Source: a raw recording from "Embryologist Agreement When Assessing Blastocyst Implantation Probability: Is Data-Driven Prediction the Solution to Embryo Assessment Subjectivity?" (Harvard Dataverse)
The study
Embryologists and a model graded time-lapse videos of human IVF embryos for implantation probability, to examine how far such assessments agree. There are no treatment or control groups.

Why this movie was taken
It is one recording of many, collected as material for grading and not chosen for a particular event; it may be uneventful. Its grade and outcome are not given. It shows one living human embryo in a round culture microwell of a time-lapse incubator (EmbryoScope-type, inferred); the large ring is the wall of the well. Grey is label-free transmitted light at one focal plane, with no fluorescent marker. There are 479 frames about 15 min apart (slightly uneven), from 1.3 h to 120.8 h on the instrument's clock; frame 100 = 26.0 h, 200 = 51.1 h, 300 = 76.1 h, 400 = 101.1 h. Clock zero is inferred to be insemination. No stimulus or treatment is recorded; insemination method, culture conditions and pixel size are unknown. The video is compressed, shrunk to 360 px and unregistered, with corner labels blanked; abrupt whole-field changes of position, focus or brightness are probably instrumental.

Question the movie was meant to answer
What does this embryo do over the recorded period, when do visible changes occur, and what in its appearance could be used to grade it?

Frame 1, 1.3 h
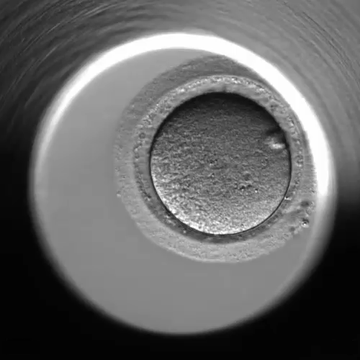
This is a human egg at the very start of development, still one cell inside its zona pellucida, the glycoprotein coat that holds later blastomeres together. Normally, sperm-triggered calcium oscillations release the egg from metaphase II. It extrudes a second polar body and forms two pronuclei, which later break down before first cleavage. Maternal stores drive the early divisions, the embryonic genome takes over mainly around the 4-8-cell stage, and cells then compact and form a blastocyst with trophectoderm, inner cell mass and cavity. The movie follows how far and how regularly this embryo goes: division timing, symmetry, fragmentation, compaction and expansion are all gradable.

At 1.3 h the cell is round with a smooth, intact membrane and finely granular cytoplasm, with a small coarser cluster that is probably organelles or inclusions. No pronuclei are visible, as expected this early, so fertilization cannot yet be confirmed. No polar body is clearly resolved; it may lie out of focus. A local dent or refractile spot at the cortex could be an injection site, a vacuole or an overlapping polar body. The coat looks thick and layered, possibly with cumulus residue outside. The egg is otherwise nearly free of cumulus cells, which suggests denudation for ICSI, though the method is unrecorded.

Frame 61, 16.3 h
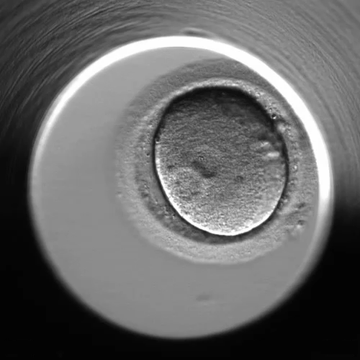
The egg shows signs of activation and is still one cell, probably a zygote building its pronuclei. By 3.3 h small refractile bodies sit between the membrane and the zona, beside the cortical dent. Their place and timing fit second polar body extrusion, which would mean meiosis II was completed, although they could be fragments. The dent fades at about 8 h and returns as a doubled mark from about 10 h beside the bodies, so an overlapping polar body now seems likelier than an injection site.

The cell draws in slightly by 6.3 h, then becomes ovoid between about 8.8 and 11.3 h, with one flank flattened, and stays so. Cortical actomyosin remodelling could cause this, but zona constraint is also possible.

From 11.3 h, and more clearly by 13.8 h, a faint rounded area with a dark patch at its edge appears near that flank. It may be a pronucleus, since sperm-aster microtubules normally gather the two around this time. By 15.3–16.3 h a second, fainter arc lies on the other side of the dark patch, so two pronuclei may already be touching there. Nucleoli cannot be counted and the second outline is incomplete, so normal fertilization is not yet confirmed.

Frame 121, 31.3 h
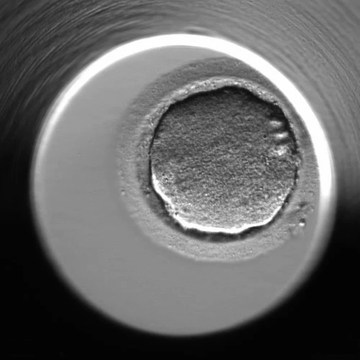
The zygote brings two probable pronuclei together, then breaks them down and appears to enter its first mitosis. By 19–20 h two rounded, finely outlined bodies lie side by side, with the dark patch between them, which supports normal two-pronuclear fertilization more strongly than before. Specks inside one may be nucleolar precursors. By about 26 h the pair sits nearer the cell centre, probably drawn there by microtubules and dynein.

Their outlines blur between about 26.5 and 28.8 h. The ovoid cell rounds up over the same period and the refractile bodies beside it shift into clear view, so the pair may have turned or drifted out of the focal plane and not yet dissolved. A rounded, sharp-edged body, probably a pronucleus, is visible near the centre at 30.8 h and gone by 31.1 h, leaving evenly granular cytoplasm. Nuclear envelope breakdown driven by CDK1 is the likely cause of this abrupt loss. The cortex begins to wrinkle at about 30 h and is ruffled all round by 31.3 h, probably by actomyosin contractility before cytokinesis.

No cleavage furrow is visible yet. If clock zero is insemination, this is late: in other embryos pronuclei fade at about 23–25 h on average (PMC7365527), so slow timing could lower the grade.

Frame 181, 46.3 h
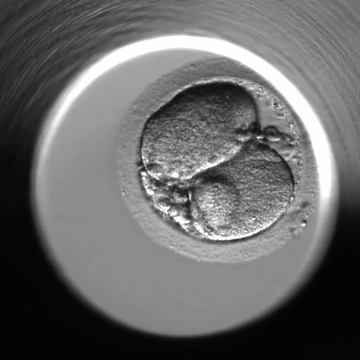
The zygote completes its first cleavage at 33.3–33.8 h: furrows dig in from its flanks and an actomyosin ring probably pinches it into two large, similar blastomeres. This follows loss of the last visible pronucleus by about two and a half hours, close to the usual gap, but it is late on the clock: other embryos average about 27 h (PMC7365527). One end of the furrow meets the small refractile bodies, which fits their being polar bodies. At the other end, a cluster of anucleate-looking fragments appears with the division, probably shed by unstable cortex, and persists.

The blastomeres then stay restless. From about 34 to 37.5 h they shift, overlap and carry deep clefts and ridges, but the clefts are gone by 38.8 h, so these were probably cortical contractions or failed furrows and not a further division. More fragments collect beside the refractile bodies during this activity. The cells lie largely stacked until about 45 h and sit side by side from 45.5 h, still two, which suggests a prolonged two-cell stage. The rounded body over the lower blastomere comes in from its margin at about 44.5 h, so it is more likely an overlapping fragment or small cell than a nucleus. Late cleavage and fragmentation would lower the grade.

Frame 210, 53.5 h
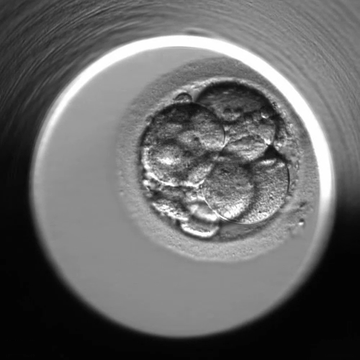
Both blastomeres go through the second cleavage round, the upper one first, taking the embryo from two cells to at least four between 46.3 and about 48.3 h. A border divides the upper cell between 46.5 and 46.8 h, and its daughters then stay crumpled and lobed until about 50 h, which suggests an unstable, contractile cortex. The lower cell becomes irregular at 47.3 h, probably as actomyosin contracts for cytokinesis, and has separated by 48.0–48.3 h into two overlapping daughters that round up by about 49.5 h. The divisions are about 1.5 h apart, so only slightly asynchronous. Because the upper right region has several overlapping contours, a fifth cell cannot be excluded.

This supports a prolonged two-cell stage: it lasted about 13 h, against about 10–12 h in many embryos, and four cells form at about 38–40 h on average (PMC7365527).

Larger rounded bodies now lie among the earlier fragments, and another sits beside the upper cells. These are probably cytoplasm shed during division, though some could be small blastomeres. From 51.0 to 53.5 h the arrangement barely changes, consistent with interphase. Delay, fragmentation and somewhat uneven cells would lower the grade.

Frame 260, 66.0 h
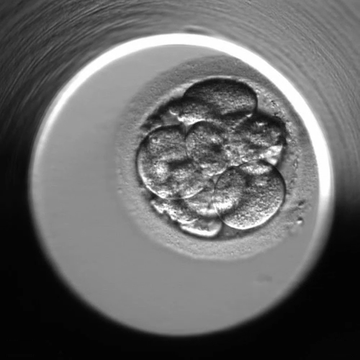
The embryo stays in a four-cell-like arrangement until about 60 h, then enters its third cleavage round in two steps. Through 59.8 h the blastomeres shift only slightly, as expected in interphase. From about 61 h the upper two become rounder and more sharply outlined, and fluid-filled space opens between them and the zona. This is probably mitotic rounding, as cortical tension rises and contacts loosen.

Between 62.5 and 63.3 h those large upper cells lose their outlines and are then replaced by smaller, overlapping ones, so at least one of them divides. The lower cells follow at 64.8–65.3 h, when a smaller, round cell separates at the lower right as a fluid gap opens beside it; a second division is likely, though sliding apart is possible. At 66.0 h the left-hand cell is notched beside a smaller rounded neighbour, suggesting further cleavage or rearrangement. At least six cells are likely, but overlap and fragments prevent an exact count.

The four-cell-like stage lasted about 14 h, and many embryos reach eight cells by about 57–60 h (PMC7365527), so the delay persists. Major embryonic genome activation normally falls around now but cannot be seen here. Fragments remain along the lower margin; there is no compaction, and cell size is uneven.

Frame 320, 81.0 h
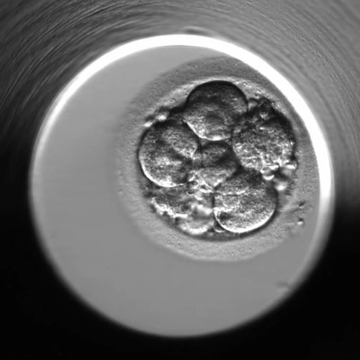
The embryo now mostly rearranges, and no clear increase in cell number is visible. From 66.0 to 71 h the blastomeres change shape and slide over one another: the broad uppermost cell rounds up, and the notched pair beside the left cell loses its outline. The sharpest change falls at 71.8–72.5 h, when a dark gap between the cells closes, borders briefly blur and the lumpy right-hand cell becomes a large, smooth one. A contractile episode, resorbed blebs or a division hidden by overlap could each explain it; no daughter pair can be identified. From 76.0 h the layout is steadier, with about five large outlines in focus around a smaller central cell or cells. Internal contours in the left and lower-right cells may mark stacked neighbours, so "at least six" remains plausible but unproven.

By about 74 h the right-hand cell is coarsely granular again, and small beads gather along its edge from about 75 h. It may be shedding cytoplasm through an unstable cortex, or deteriorating. A faint round body in the uppermost cell at 78.5 h may be an interphase nucleus.

By 81 h cell borders are distinct, so E-cadherin-based compaction has not visibly begun. Low cell number, added fragmentation and apparent slowing would lower the grade; arrest is possible, but not yet shown.

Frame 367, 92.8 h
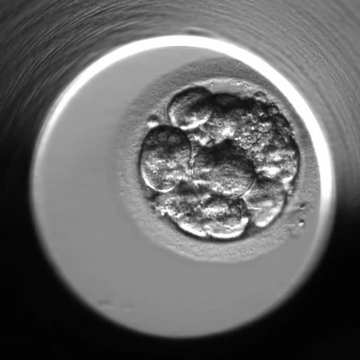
The embryo is not arrested: after a quiet spell to 86.3 h, its blastomeres become active again. Between 86.3 and 86.5 h the coarse, granular right-hand cell abruptly gives way to a cluster of small rounded bodies, and by about 87.5 h a smoother, cell-sized body sits below them. This could be a highly fragmenting division, with unstable cortex pinching off cytoplasm, or partial breakdown of a failing cell.

The other cells follow in steps. The uppermost cell loses its smooth outline at 89.8–90.0 h, is remodelled again at 91.5–92.0 h, and has a smaller ovoid cell beside it by 92.8 h. The large lower-right cell becomes angular at 92.5 h and is replaced by smaller outlines, one of them peripheral, at 92.8 h, while a broad cell occupies the centre. Divisions of both cells are likely, but sliding could explain part of this, and overlap prevents a count. Small round spots in the left cell may be vacuoles.

Some upper-right borders blur, but the other cells remain rounded, so general compaction is not evident. Many embryos have begun compacting by now, at about 79–88 h on average (PMC9883889); delay and heavy fragmentation would still lower the grade.

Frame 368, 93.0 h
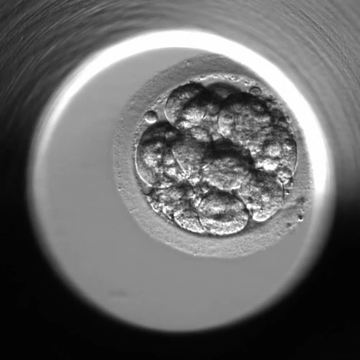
The embryo's own change in these 15 minutes cannot be separated from a new focal plane. The well rim and the fragments beneath the zona change sharpness together and the whole field shifts, so newly visible cells should not be counted as divisions. Cells were dividing or moving just before this, so real change is possible too.

The new plane does show a more cellular embryo than the earlier view suggested. A large rounded cell now stands out in the upper right, where borders had seemed blurred, with another cell-like outline beside it. An ovoid cell along the lower margin overlaps a smaller neighbour, and a further body lies between the left and central cells. Roughly eight to ten cell-sized outlines are plausible, though some may be large fragments.

This corrects the earlier reading: "at least six" probably undercounted stacked cells, and the upper-right blur was not good evidence of contact flattening. The cells still look separately rounded, with no general compaction or cavity, so the delay and fragmentation remain.

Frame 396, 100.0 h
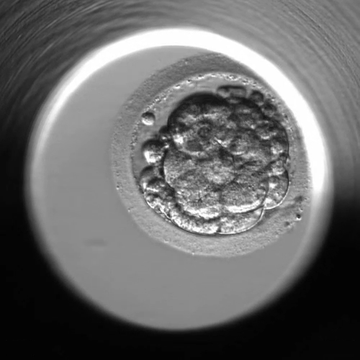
The embryo begins to compact, its blastomeres drawing together into one mass mainly between about 98 and 100 h. Between 94.5 and 94.8 h the ovoid lower cell is replaced by smaller overlapping outlines, probably a division, and more cells are evident by 96.5 h. Deep clefts still separate the cells at 98.0 h; they then shallow, and by 99.0–100.0 h the cells form a rounder, tighter mass with fainter internal borders, while fluid-filled space widens beneath the zona. In other mammalian embryos, E-cadherin adhesion and cortical actomyosin tension flatten contacts in this way.

Compaction looks partial. From about 97 h the broad left-hand cell gives way to small rounded bodies outside the mass as its material is drawn inward or shed, and more bodies remain along the top and the lower and right margins. Some are fragments; the larger ones may be excluded cells, which in other embryos often carry abnormal chromosome sets (PMC5575028). A ring within an upper cell may be a nucleus or vacuole.

No cavity is visible. Compaction favours continued development, but its lateness, against averages of about 79–88 h elsewhere (PMC9883889), and the excluded material would temper the grade.

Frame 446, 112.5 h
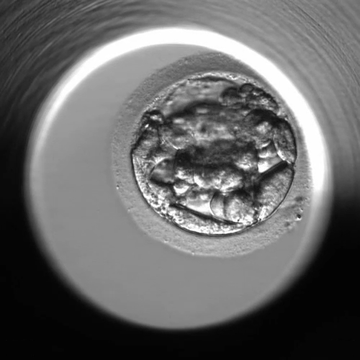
The embryo appears to move from compaction into early blastocyst formation. By 102–106 h its cell borders blur further and the mass spreads toward the zona, closing much of the surrounding fluid gap. A clear area persists at the top from about 104 h, but it lies outside the mass, bordered by loose fragments beneath the zona, so it is probably perivitelline fluid. Slits open between the lower cells from about 107 h, close at 110.0 h and reopen by about 110.5 h, which could be a brief leak or a contraction of neighbouring cells. By 111.5–112.5 h larger clear pockets appear below and to either side of the central cells, crossed by taut borders.

Outer cells are probably becoming trophectoderm, sealing tight junctions and pumping sodium so that water follows; in mouse embryos, small fluid pockets then merge into one blastocoel. Cell retraction could explain some gaps. The dark central cluster may include future inner cell mass, but its identity is unproven.

Fragments persist at the upper right and left, though some bodies called excluded may have joined the outer layer. The zona has not clearly thinned, so expansion is minimal. Cavitation improves the grade despite its lateness.

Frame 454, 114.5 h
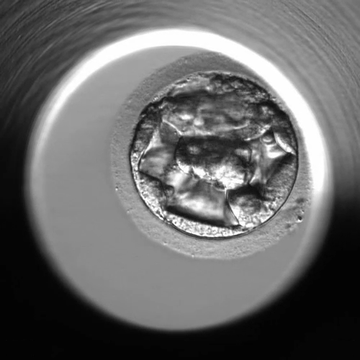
The embryo is cavitating actively, its fluid pockets enlarging and opening around the central cluster within two hours. By 113.3 h the small compartments along the lower side have given way to one broad clear space, and the pockets on either side then widen steadily. Peripheral cells are pressed into a granular rim, while taut, thin cell edges or bridges still span the gaps. Ion-driven water entry across a sealed outer layer probably supplies the pressure, and pocket fusion would explain the simpler layout. A single blastocoel cannot be confirmed in one plane.

The dark central cluster becomes more sharply isolated, making it a candidate inner cell mass, although its bridges may include trophectoderm. The rounded lower-right cell is drawn into an angular shape as the neighbouring space grows.

The clear area at the top shrinks as cells move outward and flatten the fragments against the zona, as expected of perivitelline fluid displaced by a swelling embryo. The embryo widens by only about 2% and the zona remains thick: cavitation favours the grade, but expansion is still early.

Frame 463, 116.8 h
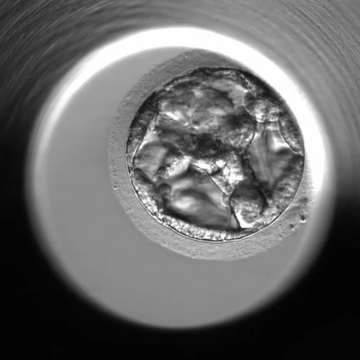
The embryo begins to expand as a blastocyst: its diameter grows by roughly 5% in about two hours, pushing the outer cells against a zona that thins slightly at most. Continued ion-driven fluid entry across a sealing trophectoderm probably supplies the pressure. The space on the right widens into a taller compartment, but cells and thin bridges still divide the fluid, so one continuous blastocoel is not evident.

The central cells reorganize quickly. The compact dark block is intact at 114.8 h but loses its clean outline by 115.3 h. By 115.8 h small, distinct cells line its lower edge, and a beaded bridge reaches toward the lower-right cell. A rounded cell bulges from its right side by 116.8 h, while the bridge is drawn straighter, probably under tension. Divisions, loosening contacts or pulling by the expanding wall could each contribute.

This weakens my earlier reading of a sharply isolated inner cell mass. Expansion favours the grade, but a loose, irregular interior would temper it.

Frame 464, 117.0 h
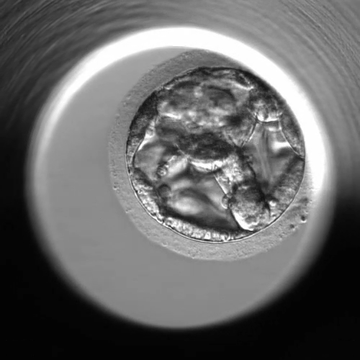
The inner cells keep remodelling within 15 minutes, while the embryo's diameter and the zona barely change, so this looks like local cell mechanics more than further expansion. The rounded cell bulging from the right of the central cluster loses its convex edge. It becomes a wedge with a straight, taut border running toward the upper-right wall cells, and the right-hand fluid space fills the vacated corner. Spreading after transient rounding, or tension through its contacts, could explain this; division is possible, but no daughter pair can be identified.

The bridge and the lower-right cell now form a more continuous column to the wall, with a small bleb beside their junction and a new bead on the far side. These suggest active cortex or shed cytoplasm.

The central dark cells regain a smoother, ovoid lower outline, so the loosening I described was at least partly reversible. They remain a candidate inner cell mass, still tethered across divided fluid compartments, and the irregular interior still tempers the grade.

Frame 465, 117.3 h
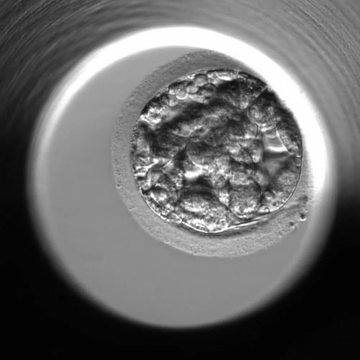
The early blastocyst partly collapses within about 15 minutes: its outer cells pull inward, its diameter falls by roughly 4–6%, and much of its cavity fluid disappears. The broad lower space shrinks to a small pocket, the left compartment fills with cells and the right one narrows. The well wall stays in place, so refocusing alone cannot explain this.

A trophectoderm seal probably leaked. In mouse blastocysts, pressure or cell division can open tight junctions; actomyosin contraction may help expel fluid here. Losing several compartments together suggests they were connected, or shared one failing seal.

The zona's outer edge also draws in, by about 3–4% of its radius, as if the stretched coat recoiled elastically; its wall does not clearly thicken. A dark, fluid-like crevice opens between the lower cells and the zona, which may hold some of the lost fluid. Small fragments that had been flattened at the upper left round up again.

Crowded cells now obscure the candidate inner cell mass. Embryos usually re-expand after collapse, but pooled studies link collapse to lower ongoing pregnancy rates (PMC10546075).

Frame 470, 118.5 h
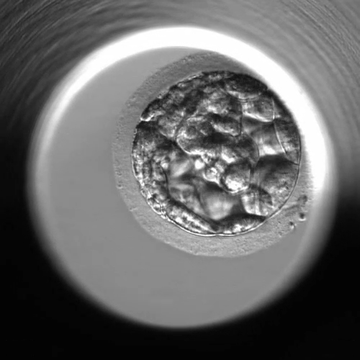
The embryo starts refilling soon after its collapse, so the leak was probably brief and the outer cells resealed. A small gap reopens along the lower side by 117.5 h, is clearly fluid-filled by 117.8 h and keeps enlarging to 118.5 h. Renewed sodium pumping, with water following, is the likely drive.

Overall diameter and zona thickness hardly change, so this is internal recavitation rather than full re-expansion. The lower wall cells flatten into a thinner rim and the crevice between embryo and zona at the lower right closes, suggesting that the first fluid is accommodated by reshaping cells and filling slack. The fragments at the upper left are pressed flat again.

Thin, straight borders still divide the lower and right-hand spaces, as stretched contacts or overlapping cells would. By 118.5 h the central cells have a smoother shared outline, with a rounded cell at the lower edge. They again form a candidate inner cell mass, still lobed. Rapid recovery favours viability; the irregular interior remains a concern.

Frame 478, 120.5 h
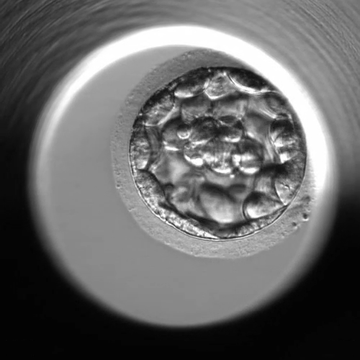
The embryo now truly re-expands: its diameter grows by about 5%, roughly regaining what the collapse cost, and the zona is pushed outward again without clear thinning. Fluid spreads to the upper side from about 119.3 h, so by 120.5 h clear space surrounds most of the central cluster. Continued sodium-driven water entry across a resealed outer layer is the likely cause. The outer cells become a wall of separate, inward-bulging cells joined by taut, concave edges; they are probable trophectoderm, not yet thin or uniform.

The lower-right wall cell rounds up at 119.3–119.8 h, then gives way to narrower, wedge-like outlines. The straight-edged cell above it also rounds and resolves into two stacked bodies by 120.5 h. Both could be mitoses, but changing wall tension or overlap could explain them.

The central cells separate into rounded, grape-like lobes with small beads, so the smooth outline I described was temporary. They remain a candidate inner cell mass, but a loose one. Recovery favours the grade; loose inner cells and few, coarse wall cells temper it.

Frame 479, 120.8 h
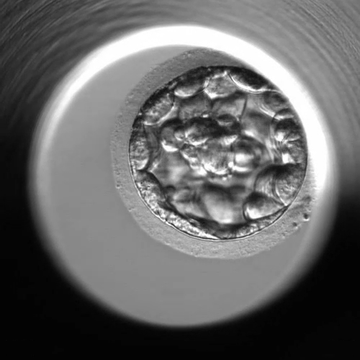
The embryo keeps remodelling cell contacts while its diameter grows by 1% at most, so re-expansion is slow over this interval. The clearest change is at the lower right: the straight-sided wall cell beside the central cluster becomes a broad dome overlapping its neighbour, and its dark link to the cluster gives way to a clear gap. Loss of a contact under tension would let the cortex round up like this; mitotic rounding is also possible, but no daughters are visible.

In the central cluster, a small round bleb flattens into its neighbours and the lower-left lobes draw into a tapering edge, so the grape-like separation partly reverses. A thin, straight border above it sharpens, probably a cell edge under tension.

The record ends with a late, recovering blastocyst that is not fully expanded. Cavitation and recovery favour its grade; slow cleavage, fragmentation, a loose candidate inner cell mass and coarse probable trophectoderm lower it. Its zona remains thick, with no hatching.

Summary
A human zygote divides inside its zona on maternal stores. Its cells later adhere, and the outer ones seal and pump sodium so that water follows and forms a cavity. These mechanisms come from other work.

Here, two probable pronuclei were hinted at by 15–16 h, clear by about 20 h, and the last nucleus-like body vanished between 30.8 and 31.1 h. First cleavage fell at 33.3–33.8 h and left fragments. The upper blastomere divided at 46.5–46.8 h and the lower by about 48.3 h, giving at least four cells; the next divisions came at 62.5–65.3 h. Counts then became uncertain; roughly eight to ten cells were plausible at 93 h. Partial compaction at about 98–100 h left fragments and possibly cells outside the mass. Slits opened from about 107 h and fluid spaces were clear by 111.5–112.5 h. The early blastocyst expanded, partly collapsed at 117.0–117.3 h, began refilling by 117.8 h and regained most of its size by 120.5 h. It ended with coarse probable trophectoderm, a loose candidate inner cell mass and a thick, unhatched zona.

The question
The movie answers partly. Development from one cell to an early blastocyst is clear (1.3, 53.5, 100.0 and 120.8 h), as are first cleavage (33.3–33.8 h), the second round (46.5–48.3 h) and the collapse (117.0–117.3 h). Gradable features include late timing, fragmentation, uneven cells and partial compaction, set against cavitation, re-expansion and the quality of both blastocyst lineages. Fertilization is probably two-pronuclear. Exact cell counts after four cells, nuclear number and lineage identity remain unresolved, because one focal plane hides stacked cells. I would expect a middling to low grade, but no grade or outcome is given, so implantation cannot be judged.

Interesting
1. The embryo may have lost much of its time before first mitosis. Against published averages (PMC7365527, PMC9883889), it was about 7 h late at pronuclear loss and first cleavage and about 10 h late at four cells, and it was still clearly late at cavitation. The step from pronuclear loss to cleavage was normal at about 2.5 h, whereas the two-cell stage (about 13 h) and the four-cell stage (about 14 h) each ran a few hours long. A prolonged zygote stage could reflect checkpoint delay or weak maternal stores. Two other embryos of the deposit cleaved at about 22.5–24 h on their own clocks. Confidence is moderate, because clock zero is inferred. Test: compare stage durations across the deposit, which avoids clock zero.

2. Bodies outside the mass at 100.0 h are no longer distinct beneath the zona at 120.8 h. Fragments at the upper left rounded up again during the collapse, so some bodies were probably only flattened; others may have been degraded or incorporated, perhaps after exclusion of abnormal cells. Confidence in their fate is low. Test: multi-plane tracking with a DNA dye, then sequencing of the bodies and the embryo in donated research embryos.

3. Several fluid compartments shrank together at 117.3 h, then refilled while thin borders still divided the space. Smaller slits had also closed and reopened at about 110.0 h. The compartments may connect, or share one seal, and taut cell bridges may disturb inner-cell packing. Confidence is high for the collapse but low for its cause. Test: three-dimensional imaging with membrane and junction markers, fluid tracers, and inhibition of sodium pumping or myosin.

